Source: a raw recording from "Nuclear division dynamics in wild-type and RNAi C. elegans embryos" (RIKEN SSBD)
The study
A collection of 3D time-lapse recordings of early C. elegans embryos, either wild type (N2) or with one gene silenced by RNAi, made to measure nuclear division dynamics.

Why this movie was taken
It is one recording of many, and was not chosen for what it shows; it may be uneventful. The embryo was filmed after RNAi of ccdc-55 (C16C10.6). Imaging is label-free DIC, so there is no fluorescent marker and grey levels reflect optical relief, not the amount of any molecule. The six panels are six focal planes of the same embryo, 3.5 µm apart, in reading order; a nucleus can pass from one panel to the next. There is no projection. The stated scale is 0.158 µm per pixel, but frames were shrunk, and whether this applies to the file as shown is not stated. There are 174 frames, 40 s apart, from 0 to 115.3 min; 144 are missing and black, leaving about 30 usable, so events may fall in gaps. Each frame was divided by its median brightness, so overall brightness cannot be compared over time. Time since fertilisation and RNAi timing are not given, and anterior is not marked.

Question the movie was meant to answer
How do nuclear divisions proceed, in time and space, in an early embryo after ccdc-55 RNAi?

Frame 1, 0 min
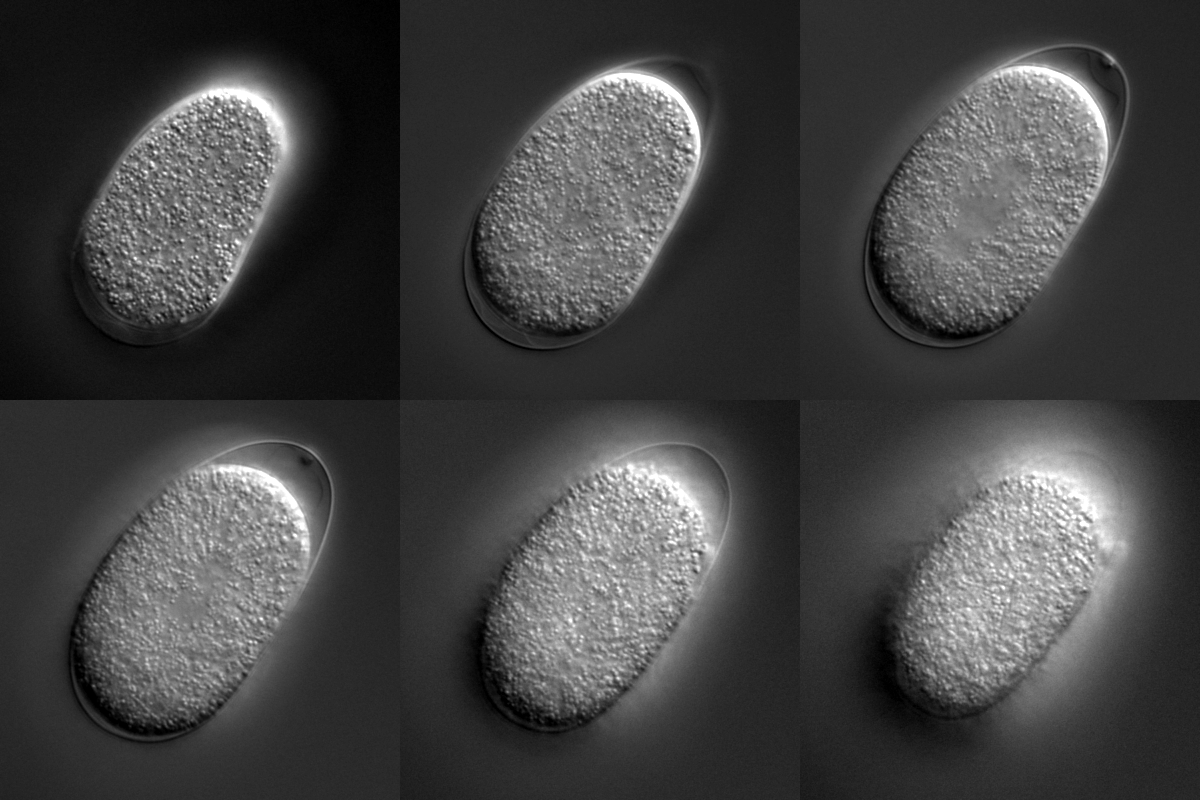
The C. elegans zygote is a single large cell packed with yolk granules inside a rigid eggshell. In wild type, the egg and sperm pronuclei meet, centrosomes build a spindle along the long axis, and cortical pulling forces shift it posteriorly, so the first cleavage makes a larger AB and a smaller P1. Later divisions are fast, with lineage-specific timing. ccdc-55 encodes a relative of human NSRP1, a nuclear speckle protein linked to splicing, and other work implicates it in larval development. This recording asks whether depleting it alters the timing or placement of early nuclear divisions; maternal protein could mask an effect.

The embryo is still one cell, probably in mitosis. No furrow crosses it and no smooth, round nucleus is visible; instead, a granule-poor zone stretches along the long axis in the third plane, with a broader clearing toward each end. Spindle microtubules and centrosomal asters exclude yolk this way, so this is probably the first spindle, near metaphase or early anaphase, although chromosomes cannot be resolved. A small body in the wider gap under the shell is probably a polar body, which would make that end anterior. So far, the zygote has evidently assembled an axially aligned spindle after RNAi.

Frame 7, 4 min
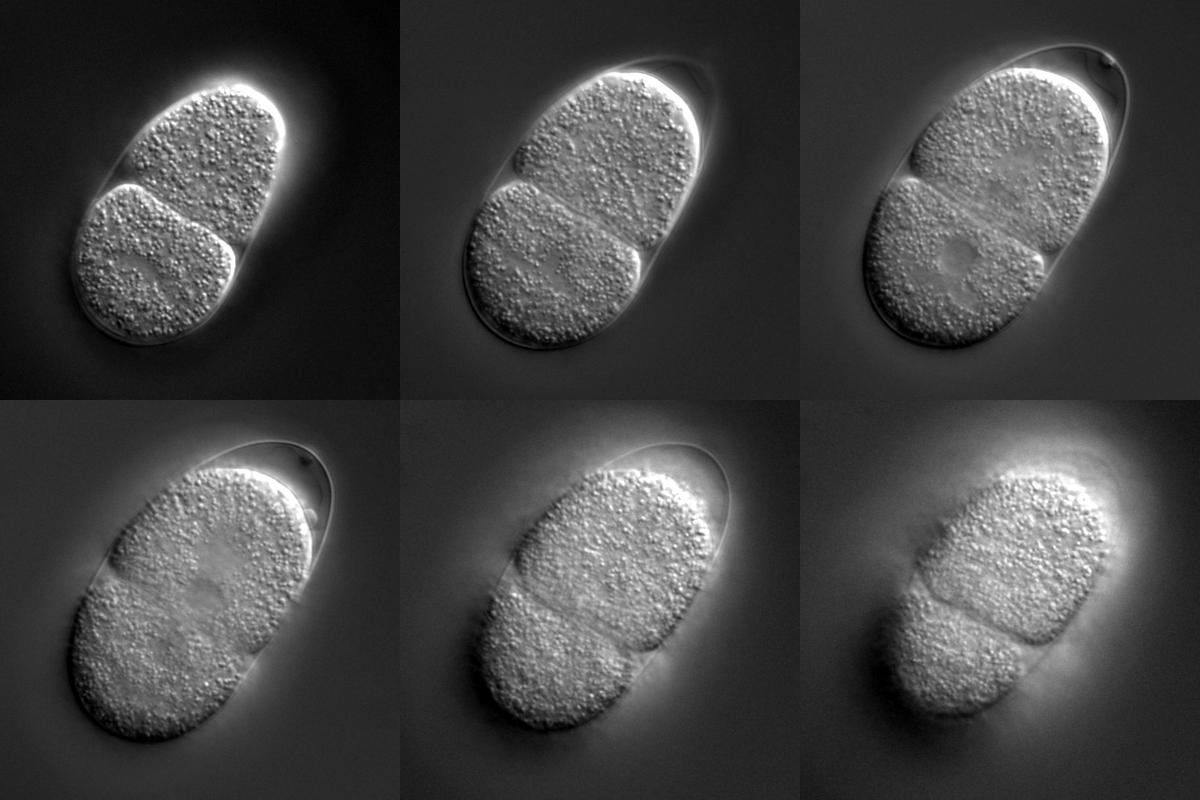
The zygote has completed its first cleavage and both daughters are leaving mitosis. By 1 min the cortex was indenting, more deeply on one flank and nearer the end opposite the presumed polar body; by 4 min a boundary separates the cells through the focal planes. An actomyosin ring, positioned by signals from the asters and spindle midzone, probably drove this. The cell at the polar-body end is larger, as expected if the spindle had shifted posteriorly; this supports calling it AB and the smaller one P1.

P1 already shows a smooth, round nucleus, and AB a fainter one near the shared boundary, suggesting that nuclear envelopes have re-formed around decondensing chromosomes. The wide yolk-free clearing anterior to AB's nucleus is probably its centrosome and aster. The furrow's early start makes anaphase likelier than metaphase at 0 min. Up to here, ccdc-55 RNAi has not blocked segregation, cytokinesis or size asymmetry.

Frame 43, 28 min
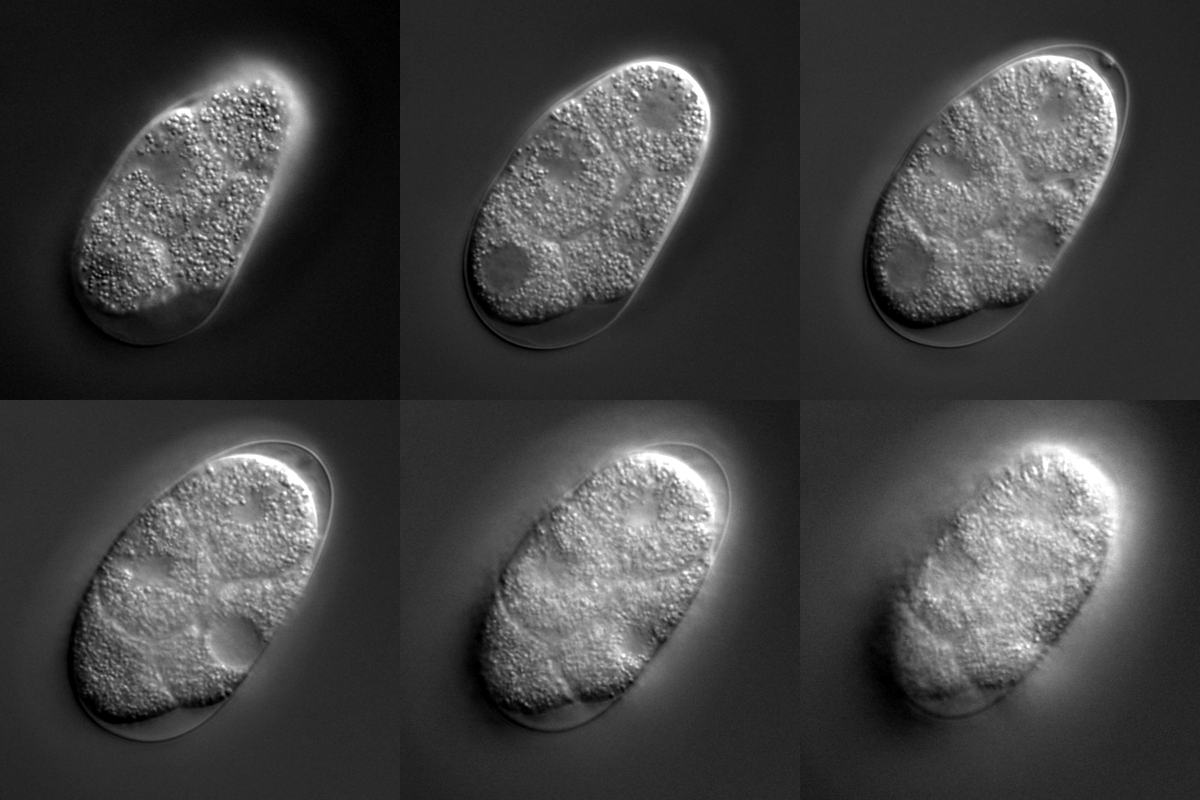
The embryo has gone from two cells to four, and the AB daughters are probably entering mitosis. At 7 and 13 min AB and P1 were both still in interphase with large, smooth, round nuclei, so both divided unseen between 13 and 28 min. The four cells are packed in a diamond. ABa lies at the presumed anterior end and ABp lies beside it. EMS is probably the cell on the opposite flank, because it touches ABa, and P2 is probably the posterior cell beside ABp, with no visible contact with ABa.

EMS and P2 still have large, smooth, round nuclei, indicating interphase or early prophase. ABa and ABp instead contain ragged, yolk-poor clearings spanning several focal planes. This suggests nuclear envelope breakdown and spindles tilted along the optical axis, although chromosomes are not resolved. AB-lineage cells normally divide before their P1-derived neighbours, so this asynchrony appears preserved. P1 fates and the order in which AB and P1 divided cannot be checked directly. Mild slowing after ccdc-55 RNAi remains possible, but there is no arrest or gross mispositioning.

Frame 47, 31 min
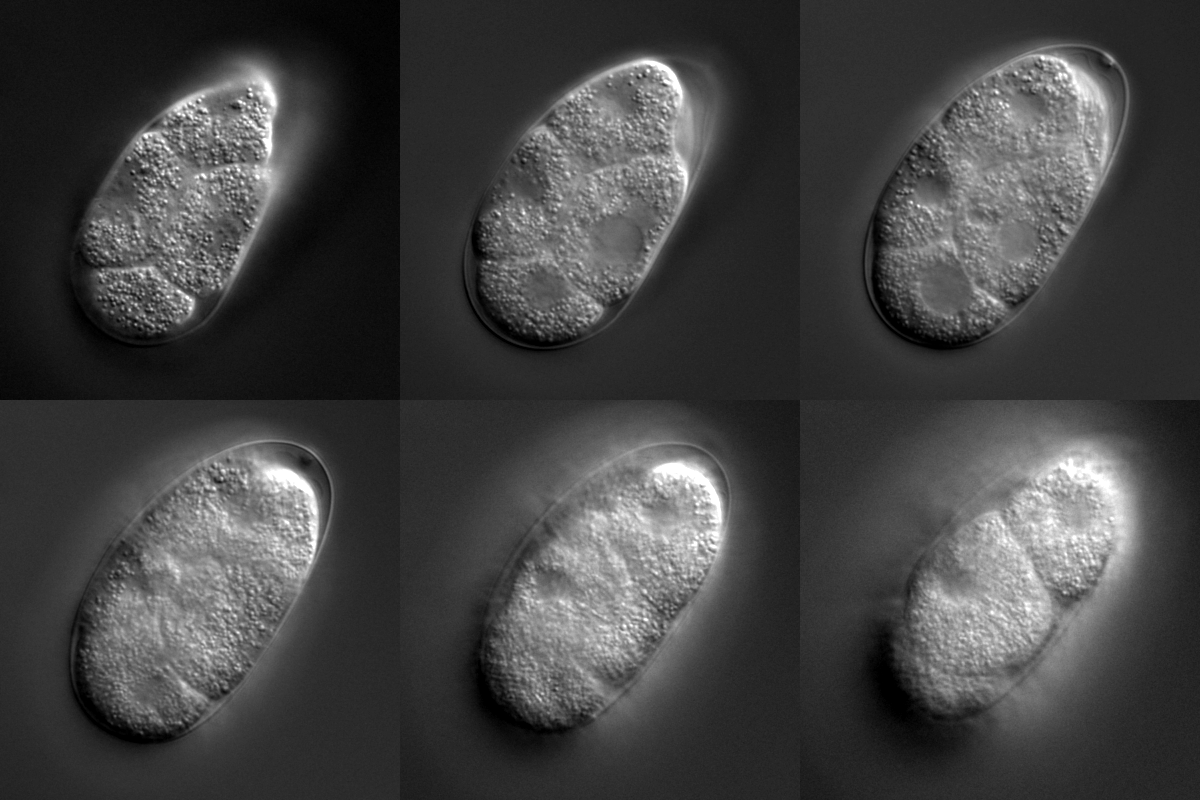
The AB-lineage cells are in late mitosis, and their division is rearranging the whole embryo. In ABa and ABp, yolk-poor clearings now lie in both the near and far focal planes, consistent with spindle poles or forming nuclei that have separated along the optical axis. In the farthest plane, a deep cleft divides two bulging AB-derived masses, but the cleavage planes between sisters are not resolved, so completed cytokinesis is uncertain.

EMS and P2 have not divided, and each keeps a smooth, round nucleus. EMS's nucleus has shifted by about 3.5–7 µm toward the first planes, starting by 29 min, while P2 has moved into the posterior gap and a space has opened at the anterior flank. The embryo has therefore partly rolled and slid inside its shell, probably because elongating AB cells push against confinement. In wild type, AB divisions also drive cell rotation, so ccdc-55 RNAi need not explain it. The AB-first order remains intact.

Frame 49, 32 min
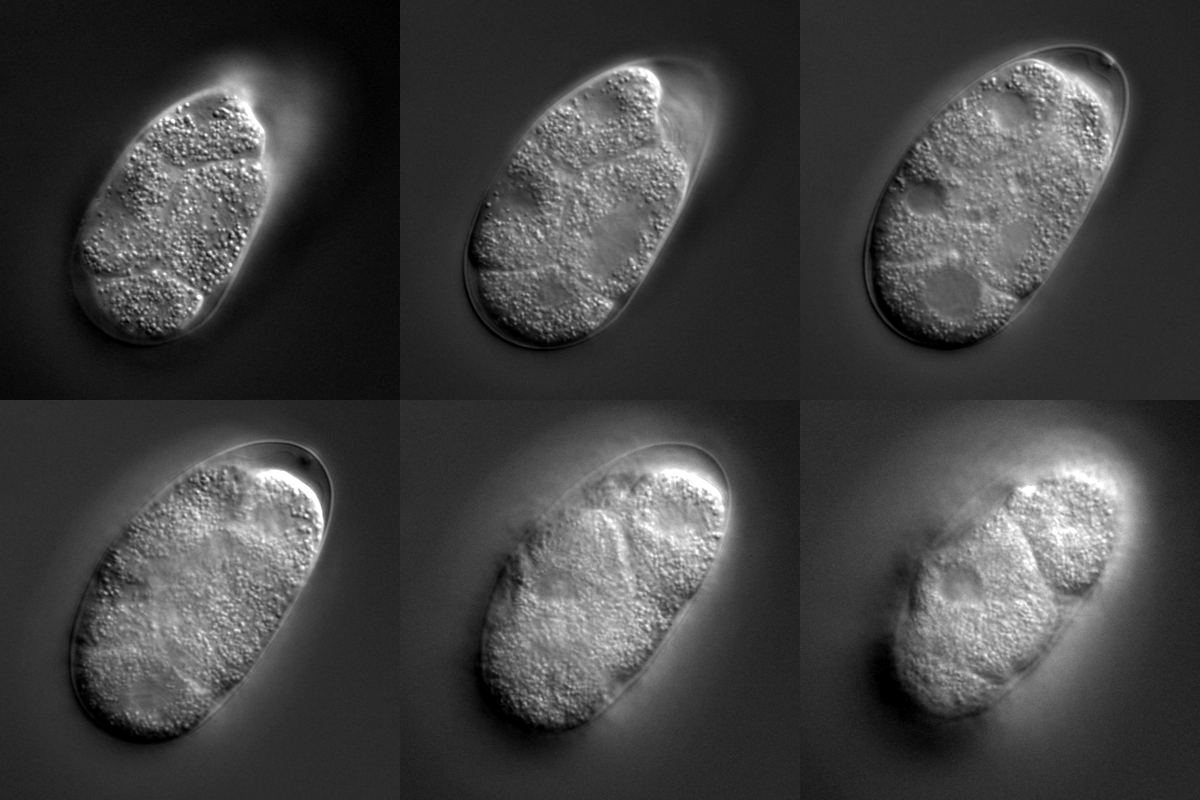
The AB daughters are finishing division and EMS is now entering mitosis. Compact clearings, the clearest with defined edges, have replaced the ragged ones in near and far planes at both the ABa and ABp positions. These are probably four re-forming nuclei, supporting the earlier spindle-pole interpretation. Boundaries around AB-derived cells are sharper too, making a six-cell embryo likely, although sister membranes remain unresolved.

The far AB cells lie toward the EMS flank and somewhat anterior to their near sisters. Wild-type embryos show such a left-right skew, but the focal direction is not stated, so handedness stays open.

EMS has lost its sharp nuclear outline, and its clearing has stretched roughly along the long axis, suggesting envelope breakdown and an elongating spindle region. In wild type, P2 signalling helps align this spindle; here that is only inferred. P2 keeps a rounded nucleus, so the AB, EMS, P2 sequence looks preserved after ccdc-55 RNAi.

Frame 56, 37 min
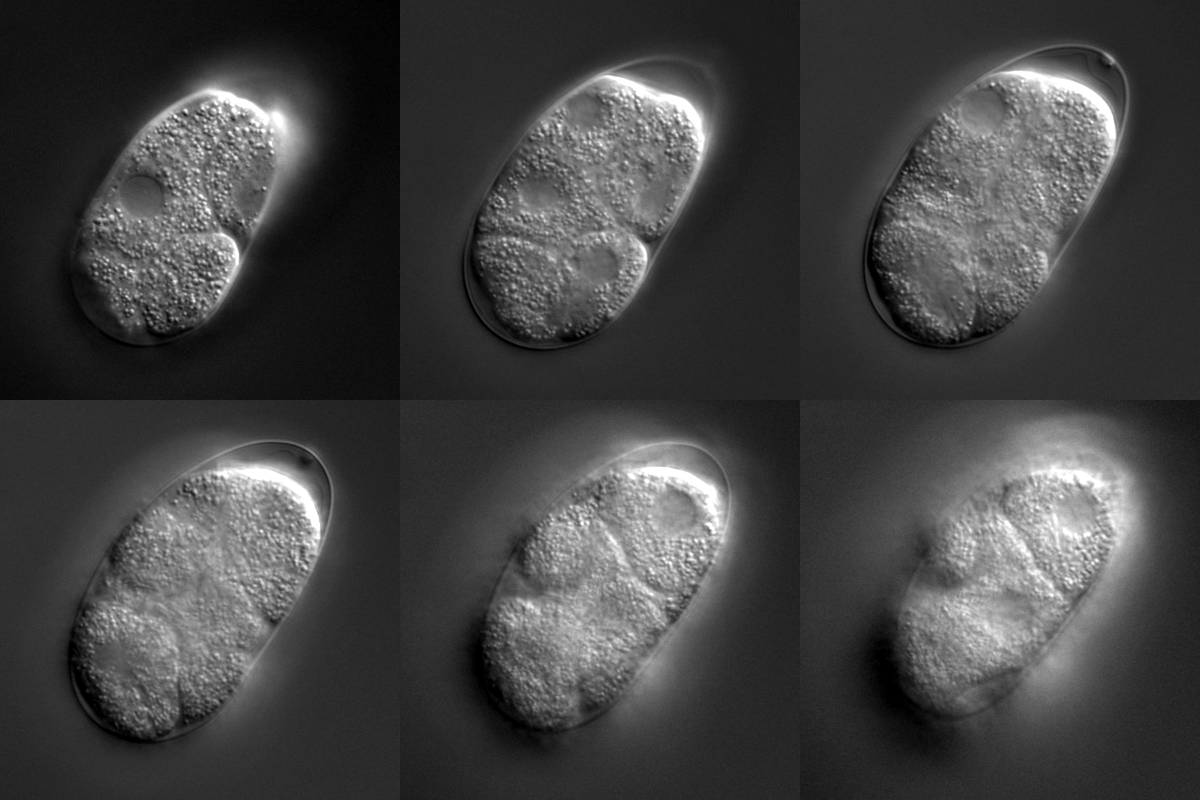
EMS has divided and P2 has probably entered mitosis, so the embryo now most likely has seven cells. At 33 min EMS still had its stretched, yolk-poor spindle region while P2 kept a round nucleus. By 37 min two cells with re-forming nuclei occupy the EMS flank, one behind the other, so the spindle did segregate roughly along the long axis. By position they are MS in front and E behind, although fates cannot be seen. Cytokinesis itself fell in the gap.

E has come to lie beside P2 at the posterior end, with a clear boundary between them. P2 has lost its crisp nuclear outline and contains an elongated, granule-poor area in the middle planes, suggesting envelope breakdown and spindle assembly. MS probably helps fill the earlier indentation behind the anterior AB cells.

Several AB nuclei are now rounder and sharper, indicating interphase. The AB, EMS, P2 order therefore persists after ccdc-55 RNAi, though this gap cannot exclude modest delays.

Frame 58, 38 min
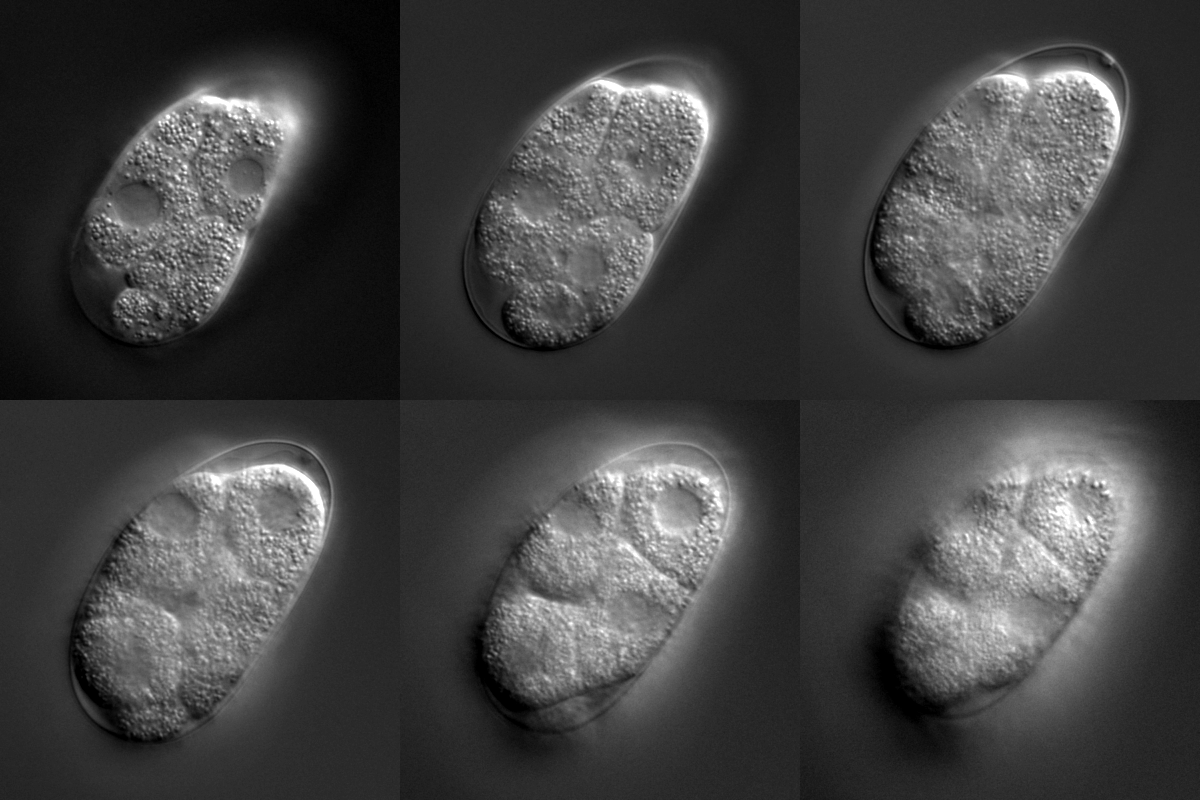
P2 is now cleaving unequally, taking the embryo from seven toward eight cells. Within about a minute, a deep notch has formed on its outer flank and a small rounded lobe bulges at the posterior end in the near planes, while a larger portion extends into the far ones. By position and size these are probably P3, beside E, and C. A granule-poor zone still reaches into the lobe in the middle planes, so cytokinesis may be incomplete. The furrow this soon suggests P2 was already in or near anaphase at 37 min, rather than assembling its spindle. In wild type, an off-centre spindle produces this inequality; ccdc-55 RNAi has not abolished it.

The other cells are also shifting. One anterior AB nucleus has sunk from the second and third planes to the fourth and fifth, MS's has moved into the first, and an anterior cleft has sharpened. Partial rolling or local cell rearrangement could explain this. AB nuclei remain round, with no sign of their next mitosis.

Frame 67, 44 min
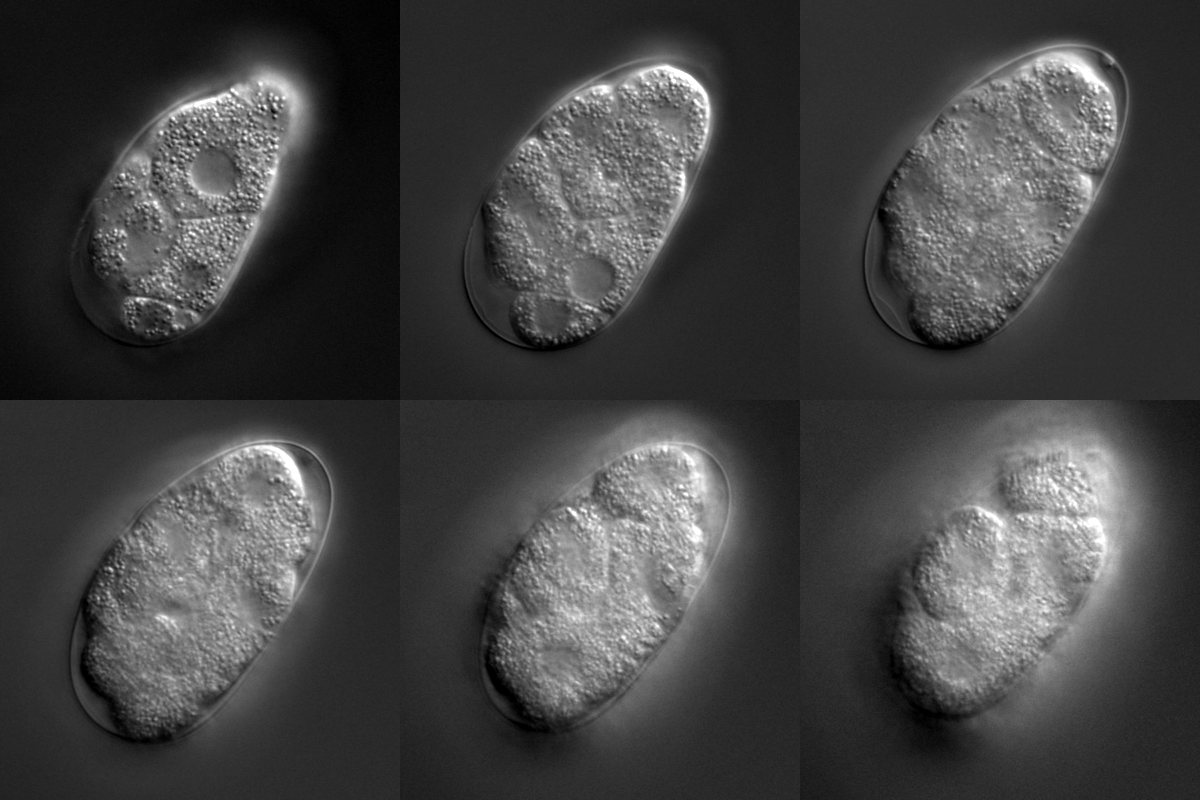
The four AB-derived cells have entered their next mitotic round, about 13 min after the previous one, while MS and E remain in interphase. The near AB cell that had a round nucleus at 38 min now holds a ragged, elongated yolk-poor clearing, suggesting nuclear envelope breakdown and spindle formation. The far anterior AB nuclei have also lost their crisp outlines. New boundaries cut off an anterior lobe there and outline a neighbouring cell containing a long clearing. Some AB cells are therefore probably in late mitosis or cytokinesis, moving the embryo from eight toward twelve cells, though the exact number is unresolved.

MS and E instead keep large, smooth nuclei, separated by a clear membrane. Beside E, the small posterior cell now has its own boundary and re-formed nucleus, supporting completed P2 cleavage into P3 and C; a faint clearing in the far posterior mass is probably C's nucleus. AB cells again lead the EMS daughters, as in wild type. After ccdc-55 RNAi the AB cell cycle is clearly running, but temperature and a control are needed to judge its speed.

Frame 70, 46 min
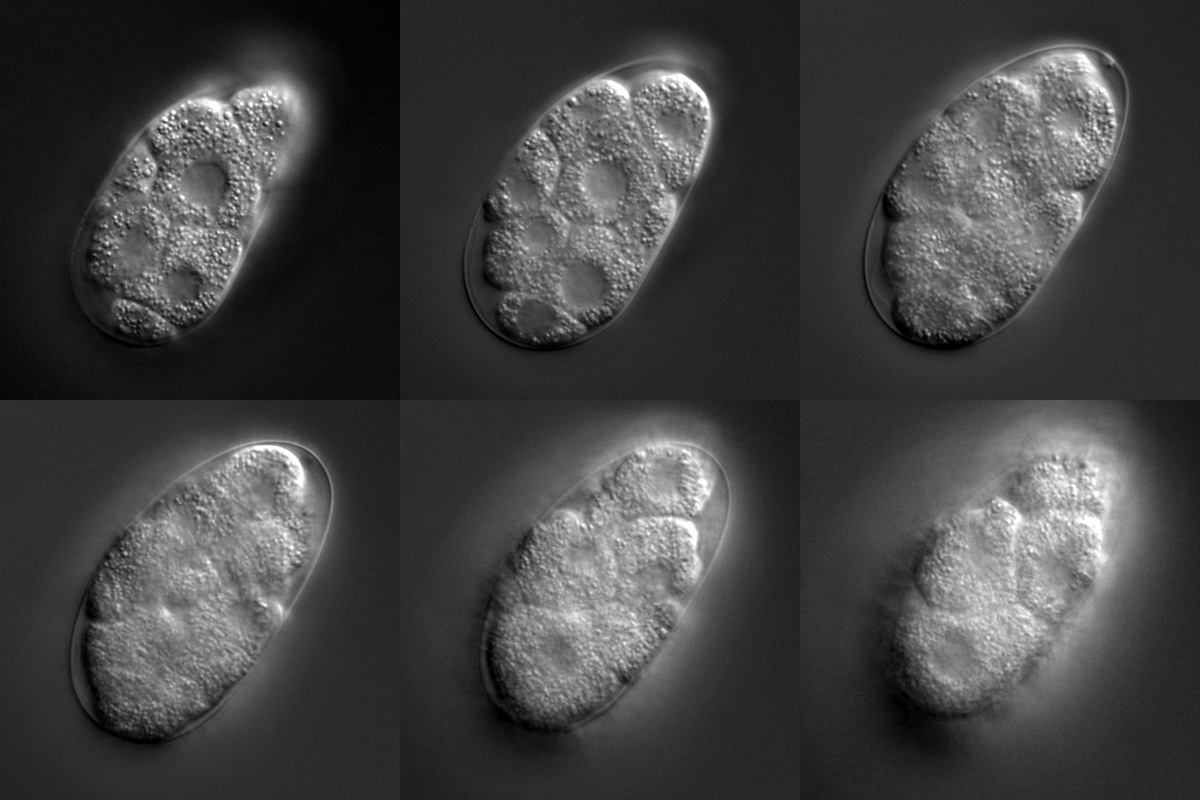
The AB-derived cells have finished, or nearly finished, their third round of division, so the embryo now probably has about twelve cells: eight AB descendants plus MS, E, C and P3. On the flank opposite MS and E, the near AB cell with the elongated clearing at 44 min has become two cells, each with a compact clearing on its side of a new curved boundary. This confirms that the clearing was a mitotic spindle region. The sister nuclei lie obliquely, nearly 60° from the embryo's long axis in the focal plane, so this AB cell did not divide along the anterior-posterior axis as EMS did. New clefts and small re-forming nuclei also appear among the anterior and far AB cells, although not all eight can be counted.

MS and E keep large, smooth nuclei, both now visible in the first two planes, probably because dividing neighbours displaced them. They remain in interphase or early prophase. C's nucleus is clearer in the far planes, strengthening its identification, and P3 is still undivided. The AB cells divided close together in time and ahead of MS and E, so ccdc-55 RNAi still has no obvious effect on division order.

